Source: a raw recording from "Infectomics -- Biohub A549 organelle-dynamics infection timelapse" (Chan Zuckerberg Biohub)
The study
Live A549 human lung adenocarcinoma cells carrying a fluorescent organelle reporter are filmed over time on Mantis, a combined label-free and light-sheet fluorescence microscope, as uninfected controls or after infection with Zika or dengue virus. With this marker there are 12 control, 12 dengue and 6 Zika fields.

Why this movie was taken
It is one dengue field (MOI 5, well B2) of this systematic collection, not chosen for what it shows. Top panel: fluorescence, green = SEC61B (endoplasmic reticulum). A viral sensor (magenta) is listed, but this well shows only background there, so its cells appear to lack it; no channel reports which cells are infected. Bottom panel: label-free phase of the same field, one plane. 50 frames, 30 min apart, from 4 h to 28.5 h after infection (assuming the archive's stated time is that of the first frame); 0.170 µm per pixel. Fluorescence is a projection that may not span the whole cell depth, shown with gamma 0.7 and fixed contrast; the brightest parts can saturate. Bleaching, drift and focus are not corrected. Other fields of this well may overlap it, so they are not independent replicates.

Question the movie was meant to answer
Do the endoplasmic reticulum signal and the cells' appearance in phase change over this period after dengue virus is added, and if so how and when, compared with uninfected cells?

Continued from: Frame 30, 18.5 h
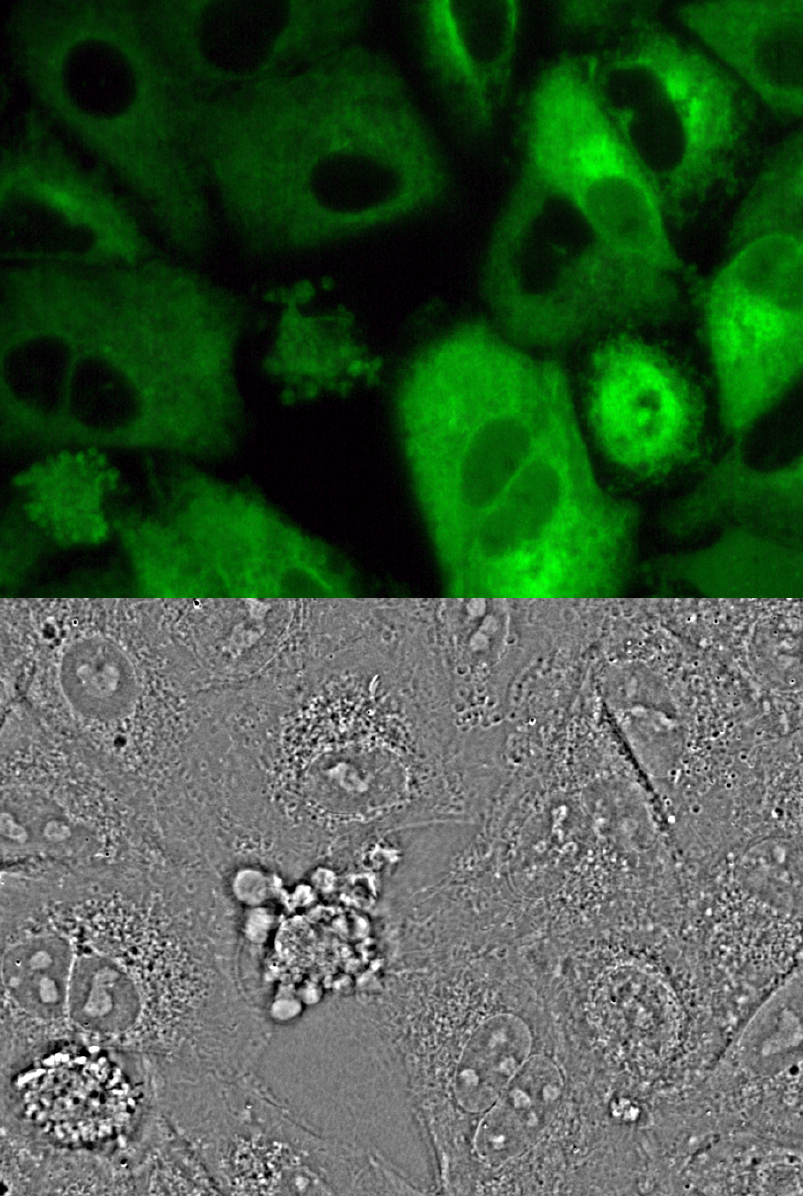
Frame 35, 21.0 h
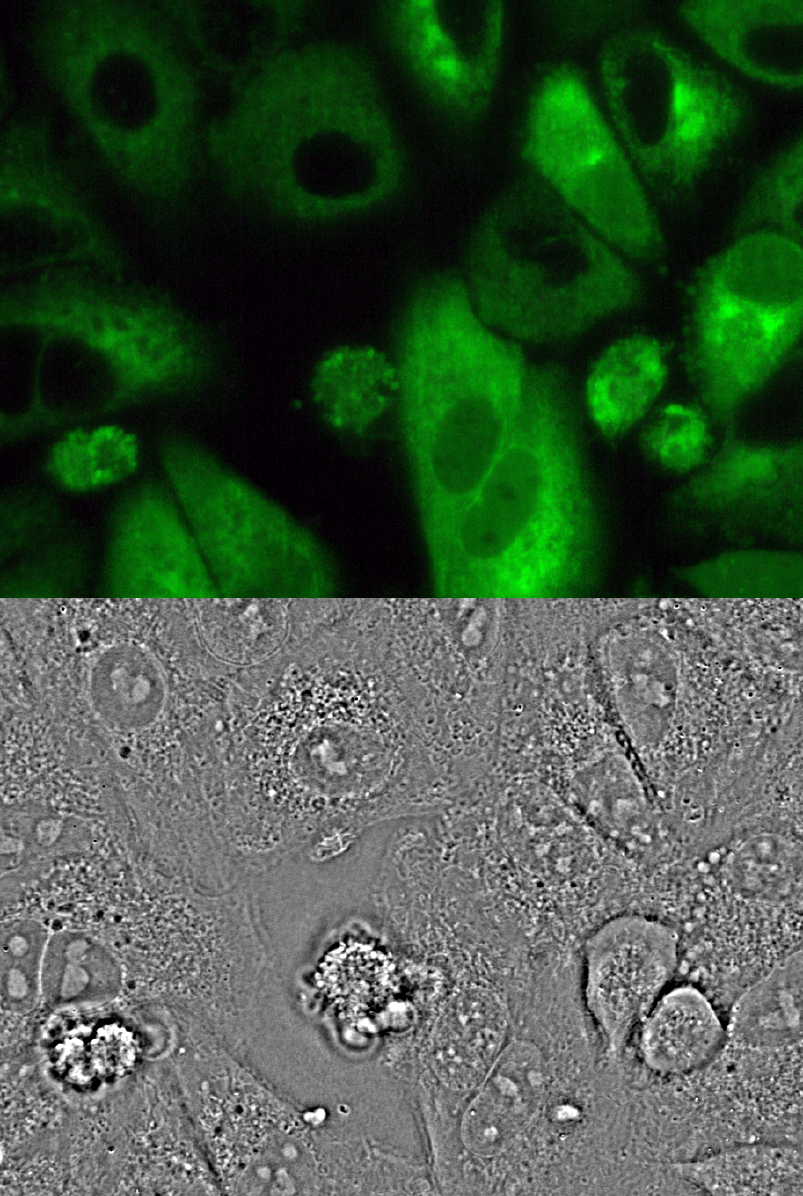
The coarse-ER cell has probably divided, so the reading at 15.5 h that pre-mitotic thickening was less likely now looks wrong. After hours of slow contraction it rounds up quickly: between 19 and 19.5 h phase shows a sharp, smooth circular edge, and the peripheral ER draws into a dense shell around one hollow. It stays round through 20.5 h, and at 21 h two smooth bodies lie side by side, each with SEC61B membrane. The ER is probably being shared between daughters as actomyosin cleaves the cell. Chromosomes and the furrow were not captured, and the unequal daughters may reflect asymmetric division or unequal respreading.

The cleft-nucleus cell shows a different ER change. Its membranes gather into a compact patch against one side of the nucleus, whose peak SEC61B by 21 h is nearly twice that of its densest ER at 13.5 h, although the field as a whole has dimmed. Zika and dengue can concentrate ER into perinuclear replication compartments, which in Zika infection increase from about 16 h [PMC10754076]; this patch could be one, or ordinary ER polarization.

The two blebbing cells never respread; they compact into granular, refractile masses, strengthening the case for death.

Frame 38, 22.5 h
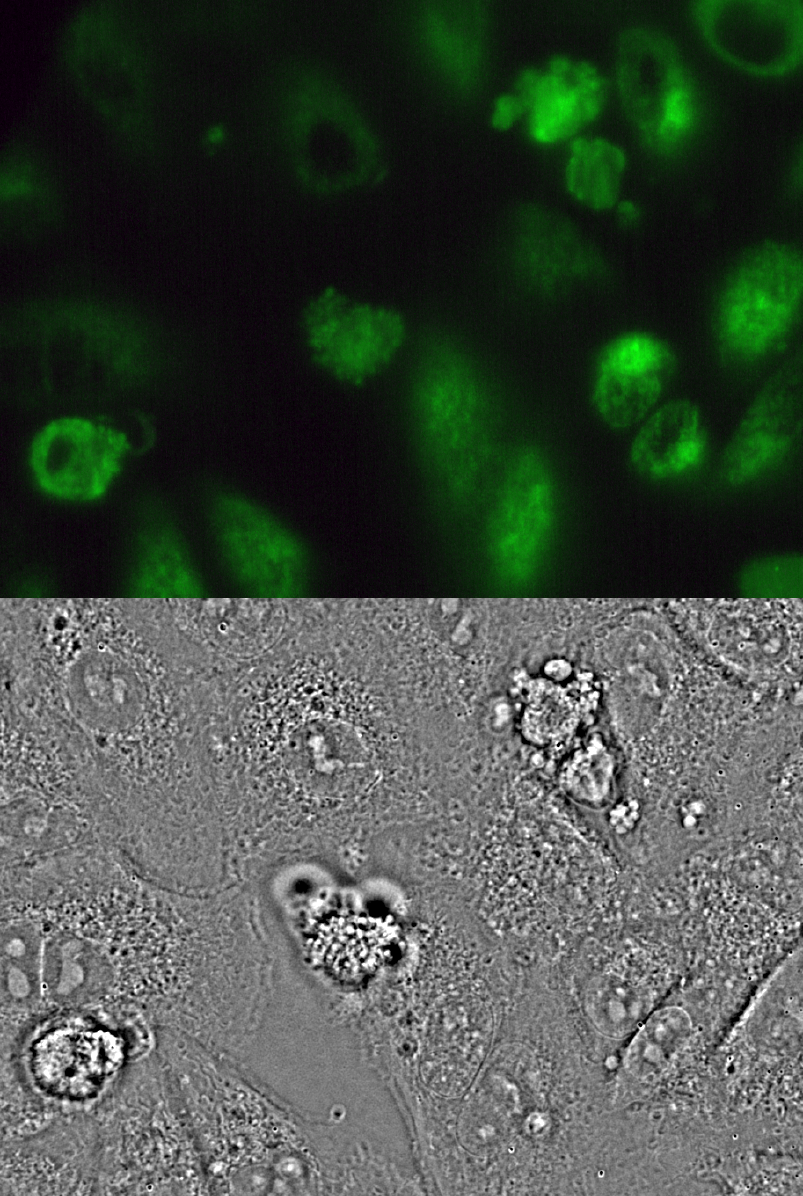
The coarse-ER cell's division is now well supported: by 21.5 h SEC61B outlines one closed nuclear envelope in each daughter, and dense ER caps sit on their outer sides, away from the sister. The upper daughter flattens first. The lower is still rounded at 21.5 h but spreads by 22 h, and by 22.5 h phase shows nucleoli in both, so they are re-entering interphase. Their mother's ER had spread around her whole nucleus long before she divided, so the caps more likely reflect how ER and nucleus settled after mitosis than an inherited layout; an infection effect is not excluded.

A third cell now appears to die. The slender cell beside the cleft-nucleus cell, probably the migrating daughter of the earlier division, narrows through 22 h, then by 22.5 h has broken into two blebbing, SEC61B-filled masses. This abrupt fragmentation fits apoptosis, so completing division did not ensure survival; dengue remains only a possible trigger. The cleft-nucleus cell keeps its compact ER patch beside the nucleus.

Spread cells progressively lose peripheral ER while their phase appearance holds, again suggesting a higher imaged depth, perhaps with bleaching, rather than ER loss.

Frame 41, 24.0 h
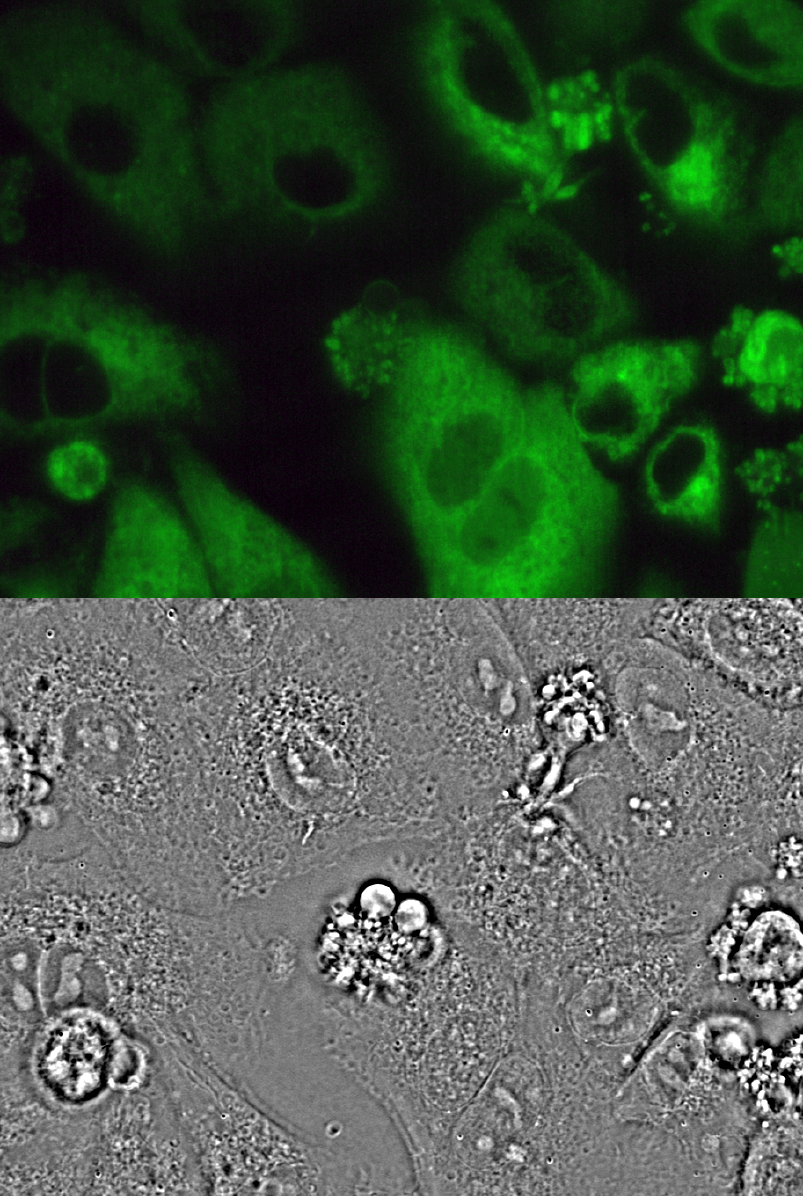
Cell death is spreading asynchronously while neighbours stay intact. At the far right, the sister of the slender cell, which had carried small SEC61B-positive knobs along its margin for hours, bulges into large blebs by 23 h, and the spread cell below it withdraws in the same half hour. So both daughters of the first division are lost within about half an hour of each other. By 23.5 h a column of blebbing, SEC61B-filled masses has replaced sister and neighbour. This again fits apoptosis, with contractile cortex forcing ER-containing cytoplasm outward. Another granular, blebbing mass appears at the left edge at 23.5 h, though where it died is unclear. The slender cell's remains break into smaller SEC61B-positive vesicles and shrivelled strands, so its death is irreversible.

The coarse-ER cell's daughters keep spreading, with closed nuclear envelopes and dense outer ER. The cleft-nucleus cell also survives with its compact juxtanuclear ER patch, so dense one-sided ER does not by itself predict early death. Broad ER returns across most spread cells at 24 h, so its loss by 22.5 h was mainly imaging depth. Most survivors show no clear virus-like ER change. Uninfected fields over the same hours contain rounding and dividing cells but no comparable accumulation of corpses, which favours a dengue effect, from one well of each.

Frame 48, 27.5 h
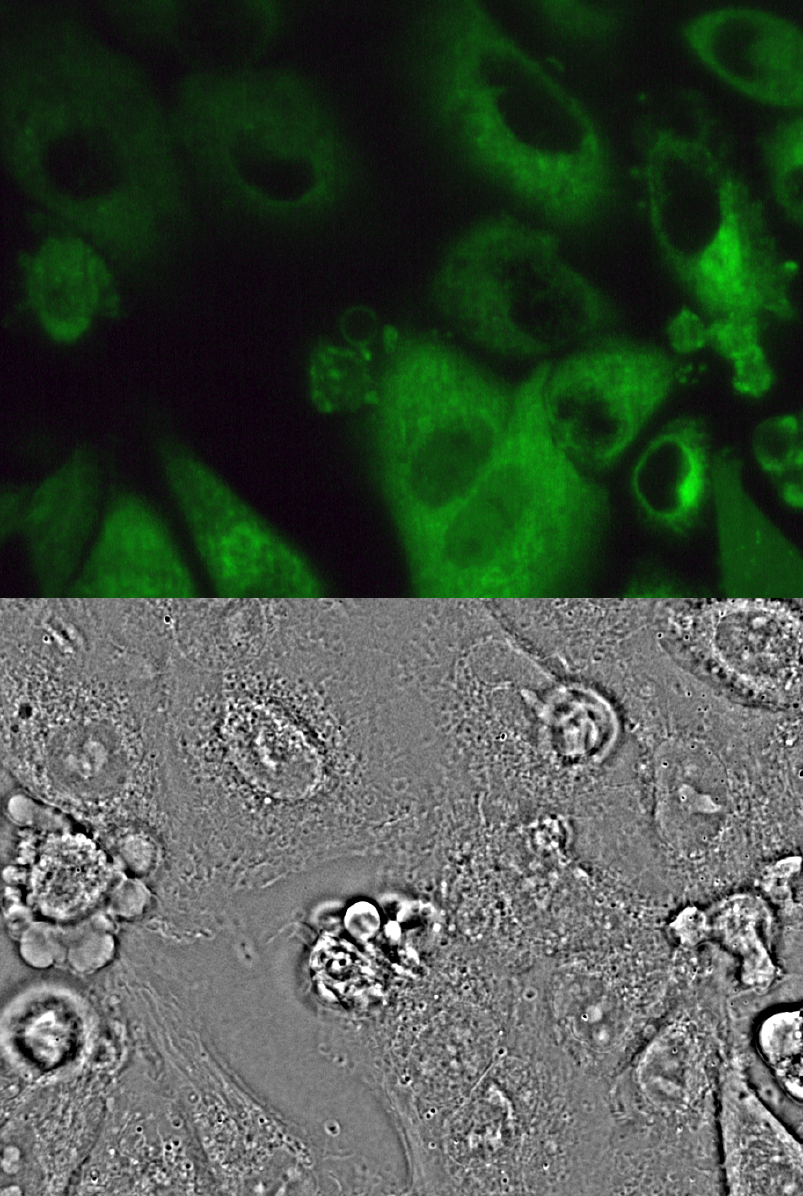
The binucleate cell on the far side of the gap has probably died, abruptly and late. SEC61B still outlines its spread body and both nuclei at 27 h, but by 27.5 h it is gone. In its place is a contracted mass with large, smooth blebs, and phase streaks like retraction fibres lie where it had spread. SEC61B stays mainly in the granular core, so the blebs are probably mostly ER-poor fluid. This fits apoptotic contraction, perhaps with swelling, without clear prior ER remodelling. Dengue remains an unproven trigger.

Older corpses are breaking down. The round one below loses SEC61B from 26.5 h, through lysis or by leaving the imaged depth. The slender cell's remains lose theirs and become a smooth-rimmed body against the upper cell, possibly engulfed or simply lying on it.

The coarse-ER cell's upper daughter flattens and evens out its ER, while its sister stays compact with one-sided ER, so cell shape and spreading probably help set the layout. The cleft-nucleus cell, although still spread, keeps its ER concentrated in a dense juxtanuclear mass.

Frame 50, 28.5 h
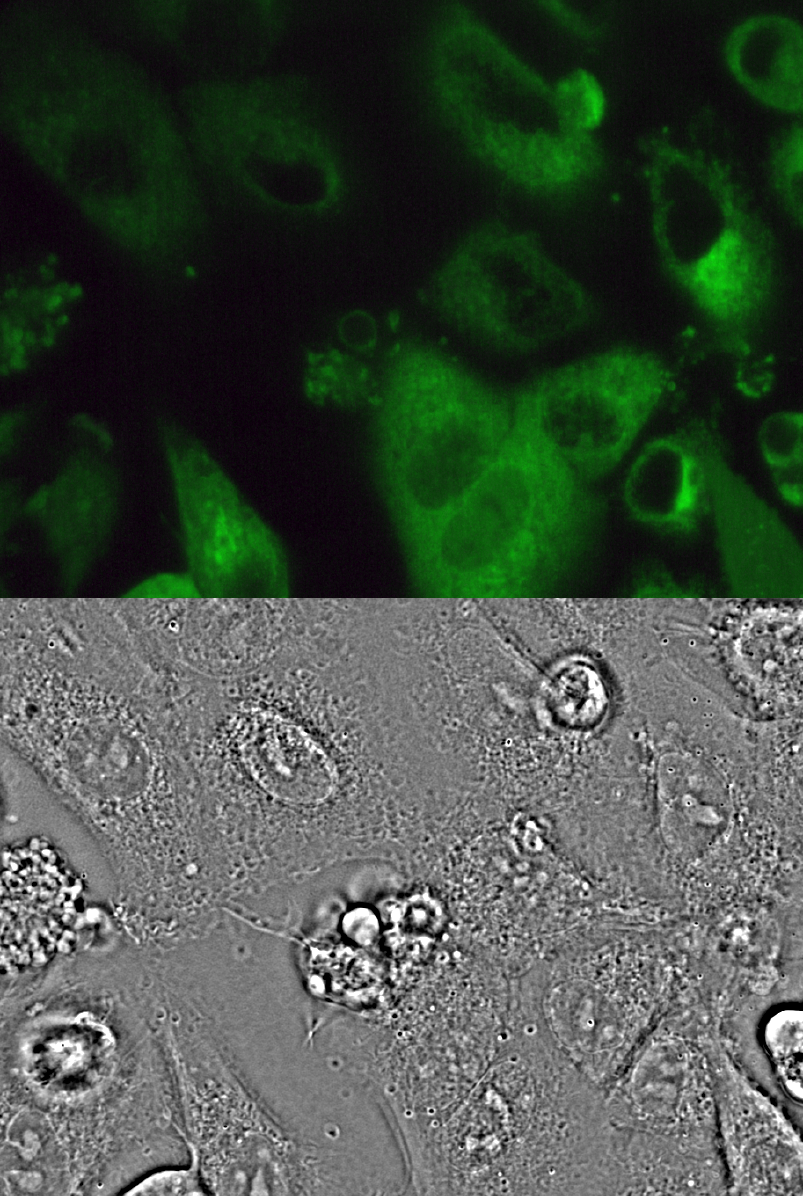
The late-dying binucleate cell moves from blebbing to fragmentation. Its large, smooth blebs are gone by 28 h, and the mass has become a cluster of small granules, with SEC61B split into separate specks by 28.5 h. This fits ER-containing cytoplasm breaking into apoptotic bodies. The far-right corpse similarly breaks down, leaving a small granular remnant while the dense-ER cell above it stays intact.

At the lower edge, another cell withdraws from a spread wedge to a smooth dome with a thin retraction fibre. It has no visible blebs, so mitotic rounding and early death both remain possible.

The round body against the upper cell abruptly shows bright SEC61B again, so its earlier signal loss was probably an imaging-depth effect, not lysis; engulfment is still unproven.

Most remaining cells keep recognisable nuclei and ER. Dense ER beside the nucleus persists in the cleft-nucleus cell and the compact coarse-ER daughter, but not across the field. The field therefore ends with asynchronous death and no shared ER remodelling. Three uninfected fields end crowded and almost free of blebbing corpses, which favours dengue as the cause, but infection status is unreported and only one well of each is compared.

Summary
These A549 cells form a migrating, dividing sheet. Their SEC61B-labelled ER is continuous with the nuclear envelope and follows the cells as they spread, round up and die. From 4 to 11.5 h, ruffling cells narrowed an open gap, with ER filling in behind their leading edges. A far-right cell rounded and divided by 12 h. The coarse-ER cell contracted slowly, rounded by 19.5 h and divided by 21 h; both daughters had closed envelopes at 21.5 h. From about 18 h the cleft-nucleus cell gathered its ER into a compact patch beside the nucleus, kept to the end. From 17.5 h cells died asynchronously: the lower-left and middle cells by 18.5 h, both daughters of the first division at about 22.5 and 23 h, a neighbour of the second by 23.5 h and a binucleate cell at 27.5 h. Each blebbed and compacted or fragmented, which fits apoptosis, with ER carried into many fragments but largely absent from the biggest blebs. The opening partly returned where cells were lost. Many neighbours, including the bright binucleate cell, survived.

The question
Largely answered for phase, partly for ER. Cells are intact until 17 h, then blebbing, highly refractile remains accumulate, to about 4 to 7% of the field after 23 h. Two other fields of this well also reach several percent, mostly after 23 h. Three uninfected fields stay below about 1% apart from a brief rise when a cell rounds to divide, and they end crowded. That favours a dengue effect, but each condition is one well and no channel identifies infected cells. The ER changes most in rounding, dividing or dying cells; there is no remodelling shared by all survivors. The field-wide losses of peripheral ER near 7, 17 and 22.5 h occur at the same times in uninfected fields, so they are imaging depth, not infection. Between 9 and 27 h the typical SEC61B signal of labelled areas falls by roughly a quarter to a third in the dengue fields and by about 4 to 12% in uninfected ones, so bleaching alone probably does not explain it; loss of bright cells, thinner cells and lower crowding could contribute. Fine remodelling would probably escape this imaging.

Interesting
1. The cleft-nucleus cell's ER patch nearly doubled in peak brightness between 13.5 and 21 h while the field dimmed. Zika and dengue concentrate ER into perinuclear replication compartments, which in Zika infection increase from about 16 h [PMC10754076]. Dense ER foci were also about twice as extensive late in three dengue fields as in three uninfected ones, by a crude measure, yet one-sided ER occurs in uninfected cells too. Low to moderate confidence. Test with viral RNA or antigen staining in the same cells. Loss of round refractile bodies, by contrast, is no dengue sign: they became scarcer in uninfected fields too.

2. Death is abrupt in some cells: the middle and far-side binucleate cells look intact one frame before blebbing, without visible ER collapse. Others gave warning: the lower-left cell withdrew first, and the first division's right daughter carried small marginal knobs for hours. The timing is well supported, the mechanism is not. Test with caspase and ER-stress reporters, caspase inhibition and a per-cell infection sensor.

3. The coarse-ER cell thickened for hours before dividing, and its daughters began with dense ER caps facing away from each other. One daughter later evened out its ER as it flattened, so shape probably contributes. Moderate confidence. Test with volumetric imaging, chromosome and microtubule markers, and adhesion manipulation.

